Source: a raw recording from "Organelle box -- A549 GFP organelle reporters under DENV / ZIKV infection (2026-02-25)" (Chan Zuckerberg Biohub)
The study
Live A549 human lung adenocarcinoma cells, each well carrying one GFP-tagged organelle marker, were imaged in 3D every 6 hours on a spinning-disk confocal under dengue infection, Zika infection or no infection (two control wells). With this marker there are 9 dengue fields (well C3), 8 Zika (D3) and 17 uninfected (A3, B3).

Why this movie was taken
It is one field of the dengue well in a systematic collection, not chosen for what it shows. Left: GFP-tagged NCLN, an endoplasmic reticulum marker, as a maximum projection that may not span the whole cell depth, shown with gamma 0.7; the brightest parts can saturate. Right: label-free phase of the same field, one plane. Scale 0.352 µm per pixel. Four frames, at 0, 6, 12 and 18 h after the first; filming began a few hours after virus was added, dose not given. No channel reports which cells are infected. Cells can move, divide or detach unseen between frames. Bleaching, drift and focus are uncorrected. Fields of one well may overlap and are not independent replicates.

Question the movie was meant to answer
Do the ER marker's distribution and brightness, or the cells' shape and number, change over 18 h in the dengue well, and does any change differ from uninfected wells?

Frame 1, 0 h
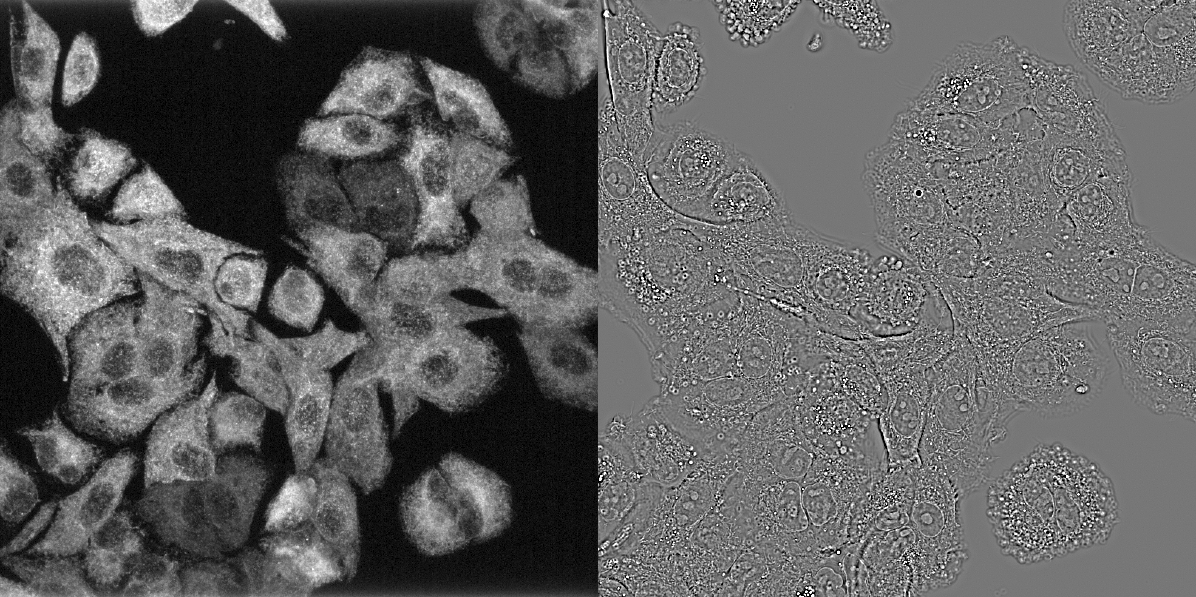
A549 cells, an epithelial line from a lung adenocarcinoma, make membrane and secretory proteins at the endoplasmic reticulum, a membrane network continuous with the nuclear envelope. NCLN (nicalin) sits in that membrane; in other work it partners NOMO and TMEM147 in a translocon complex that serves multi-spanning proteins (PMC7505659). Dengue virus depends on the same organelle: its polyprotein is translated and inserted there, and its proteins remodel ER membrane into replication vesicles (PMC8041242). The experiment asks whether this occupation visibly redistributes the marker or costs cells their shape or attachment.

A few hours after virus addition, the ER looks broadly intact. NCLN fills the cytoplasm as a fine mesh, often densest around the nucleus and thinning toward spread margins, while nuclei are dim; single tubules are not resolved. A few cells already pack their ER to one side: in an isolated pair the nuclei abut and the ER lies on the outer sides, and a small edge cell has its nucleus pushed against one border. Most cells are flat and joined in islands with free space around them. One large outline appears to enclose three nuclei, through failed division, fusion or closely apposed cells. Neighbours differ severalfold in NCLN signal, probably through unequal tag expression, and compact cells look brighter partly because they are thicker. Phase shows some cells crowded with granules or vesicles. None of this identifies infected cells, so this is an early baseline, not a pre-infection one.

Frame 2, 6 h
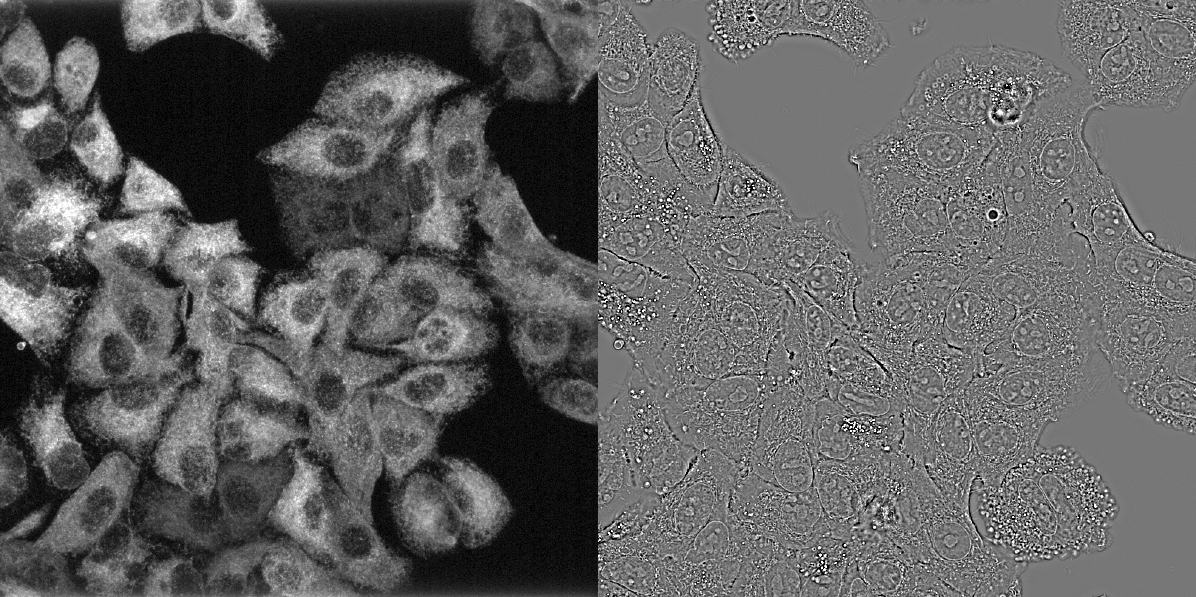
Over these six hours the epithelium mainly spreads, moves and becomes more closely packed, and the area covered by cells grows from about 66 to 72% of the field, with no sign yet of widespread rounding or loss. The two compact neighbours at the centre have probably flattened into the sheet, filling part of the gap beside them. Phase shows a refractile cluster lying on one cell of the upper island, probably a dead fragment or vacuoles, so a little death may already be occurring.

At one edge, the broad cell with a large nucleus has given way to two cells whose nuclei face each other, with ER concentrated on opposite sides. They are probably its daughters, though division fell between frames. NCLN is dense beside their nuclei and frays into sparse strands outward. The isolated pair and the small edge cell already held their ER this way at 0 h, and uninfected cells of this experiment do too, so polarity, thickness or recent division explains it at least as well as viral remodelling. Most other cells keep a continuous perinuclear mesh.

A boundary now separates one of the three nuclei that shared an outline from the other two, so these may be closely apposed cells, though movement makes the match uncertain.

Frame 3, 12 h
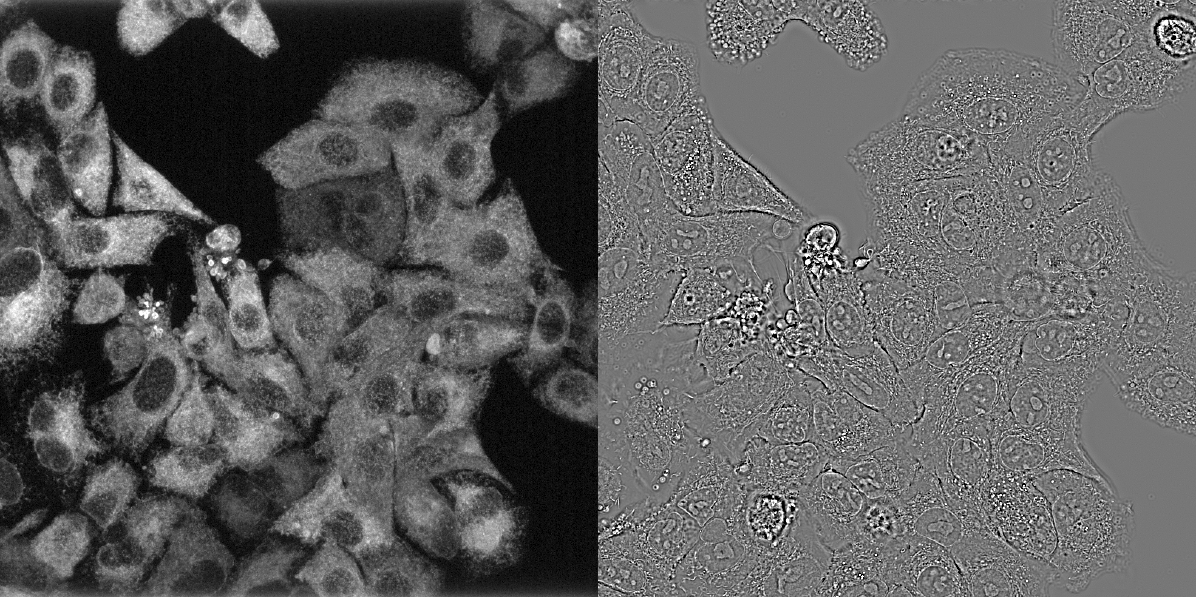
Cells are now dying, most clearly in one patch of the sheet. Where the epithelium was continuous at 6 h, a gap has opened, bordered by shrunken cells, a small rounded body and clusters of blebs that look granular and refractile in phase. NCLN shines brightly in these blebs, often as rings, so ER membrane has probably been packed into the fragments as the cells broke up, as in apoptosis, where ER and Golgi fragments enter blebs (PMC3972681). Their brightness more likely reflects condensed membrane than new NCLN synthesis. Beside the gap, one survivor has drawn out into a narrow wedge.

Death is not confined to that patch. Two refractile granular clumps lie over the lower sheet with no matching NCLN, perhaps remains above the projected depth, and a compact cell in a far corner is rounded, bright in NCLN and vacuolated in phase, which suits death better than division. Dengue could have triggered this, but so could ordinary turnover or imaging stress. Uninfected fields at this time also hold occasional refractile remnants, but none of four examined has a comparable gap ringed by blebs; the infection status of these cells is unknown.

Most other cells stay attached with a nearly even ER mesh. Near the edge, some cells still have dense one-sided ER fraying outward, so that pattern persists without becoming general.

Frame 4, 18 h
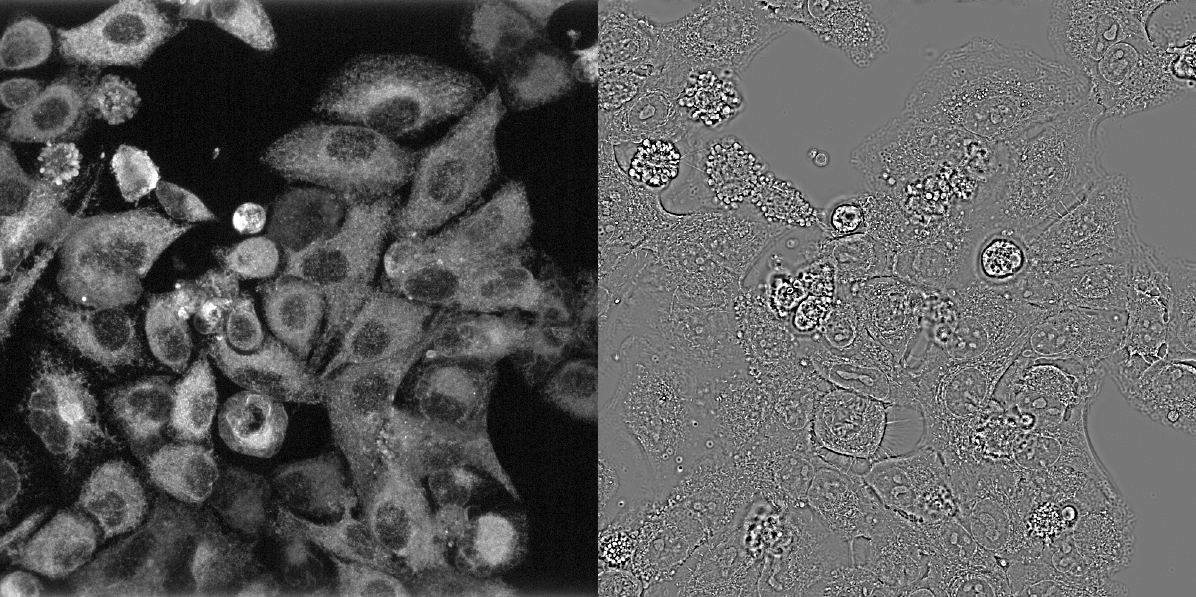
More cells are dying, above all along the sheet's border near the first patch. Where cells were attached at 12 h, two are now rounded and covered in blebs, and a third has shrunk into a bright, ragged-edged body. NCLN outlines the blebs, so ER membrane is being packed into them, which fits apoptosis, though no caspase or membrane-integrity marker confirms it. Phase also shows more granular clumps with little matching NCLN, perhaps debris above the projected depth, so NCLN alone undercounts damaged cells. The bright corner cell is now a refractile remnant, confirming death over division.

Survivors have partly refilled the gap, and fragments remain against them, but the area covered by cells has stopped growing, at about 69% of the field. Lower in the sheet, a cell has rounded on retraction fibres. Short thick threads, very probably condensed chromosomes, replace its nucleoli in phase, and NCLN surrounds an irregular dark centre, so it is entering mitosis, in prophase or prometaphase. Division therefore continues beside death.

Frayed, one-sided ER persists in a few cells, while most keep a perinuclear mesh. About ten sites in this field hold dying cells or remains, against none to two in each of four uninfected fields at the same time. That makes a dengue contribution plausible, but these cells' infection is unreported and a second dengue field shows only about four such sites.

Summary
A549 cells keep their ER as a membrane network around the nucleus, and NCLN, which other work places in a translocon complex for multi-spanning proteins (PMC7505659), reports where that membrane lies. Dengue makes its proteins and replicates its genome on this same ER, so infection could reshape it and eventually kill the cell.

At 0 h, most cells held a fine perinuclear mesh, with NCLN differing severalfold between neighbours, and a few already packed their ER to one side of the nucleus. By 6 h, the sheet had spread and packed more closely, and two probable daughters at one edge held ER on opposite sides, fraying outward. By 12 h, cells in one patch had broken into NCLN-bright blebs, opening a gap, and remains lay elsewhere. By 18 h, more cells along the nearby border had rounded and blebbed, survivors had partly refilled the gap, and one cell had rounded to enter mitosis. Blebbing fits apoptosis, but its cause and the infection status of these cells are unknown.

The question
This movie, with four uninfected fields and a second dengue field, answers the question partly. ER distribution shows no dengue-specific change: dense, one-sided, frayed ER is present in a few cells from 0 to 18 h and also occurs in uninfected cells. NCLN brightens in fragmenting cells, probably because membrane is condensed. Across the remaining cell area its median falls about 23% over 18 h, and about 31% in the second dengue field, against 2 to 15% in the uninfected fields; spreading, density and bleaching could contribute, so this is suggestive only. Shape and growth differ more clearly. Cells cover 66, 72, 71 and 69% of this field in turn, a net gain of 3 points, whereas the uninfected fields gain 19 to 24 points and the second dengue field 12. Dying cells or remains occupy about ten sites here at 18 h, about four in the second dengue field and none to two in each uninfected field. Cell number was not counted. Fields within a well are not independent, dengue has one well, and infection is unreported, so the difference fits dengue damage without proving it.

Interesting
1. Edge cells, including one with two nuclei at 12 and 18 h, hold dense ER beside their nuclei with sparse strands outward. The same arrangement at 0 h and in uninfected wells favours polarity, thickness or recent division over a viral compartment (moderate confidence). Staining for double-stranded RNA and NS3, with electron microscopy, would show whether replication sites hide within it.

2. The clearest deaths at 12 and 18 h cluster around the gap, although others occur elsewhere. Local viral spread, bystander signals or loss of attachment could explain this. In other work, A549 cells all infected with dengue still looked like mock cells at 28 h (PMC3966871), so deaths this early need not be direct killing, though strain and dose may differ. Clustering is moderately sure from one field; its cause is not. Frequent imaging with a caspase reporter and an infection sensor, alongside uninfected fields, would show whether deaths follow infected neighbours.

3. Some granular clumps in phase, at 12 h and more at 18 h, carry little NCLN and lie over apparently intact cells. They may be debris above the projected depth, remains of low-expressing cells, or fragments being engulfed by neighbours. Engulfment is a guess. Full-depth stacks with membrane and acidic-compartment dyes would distinguish these.

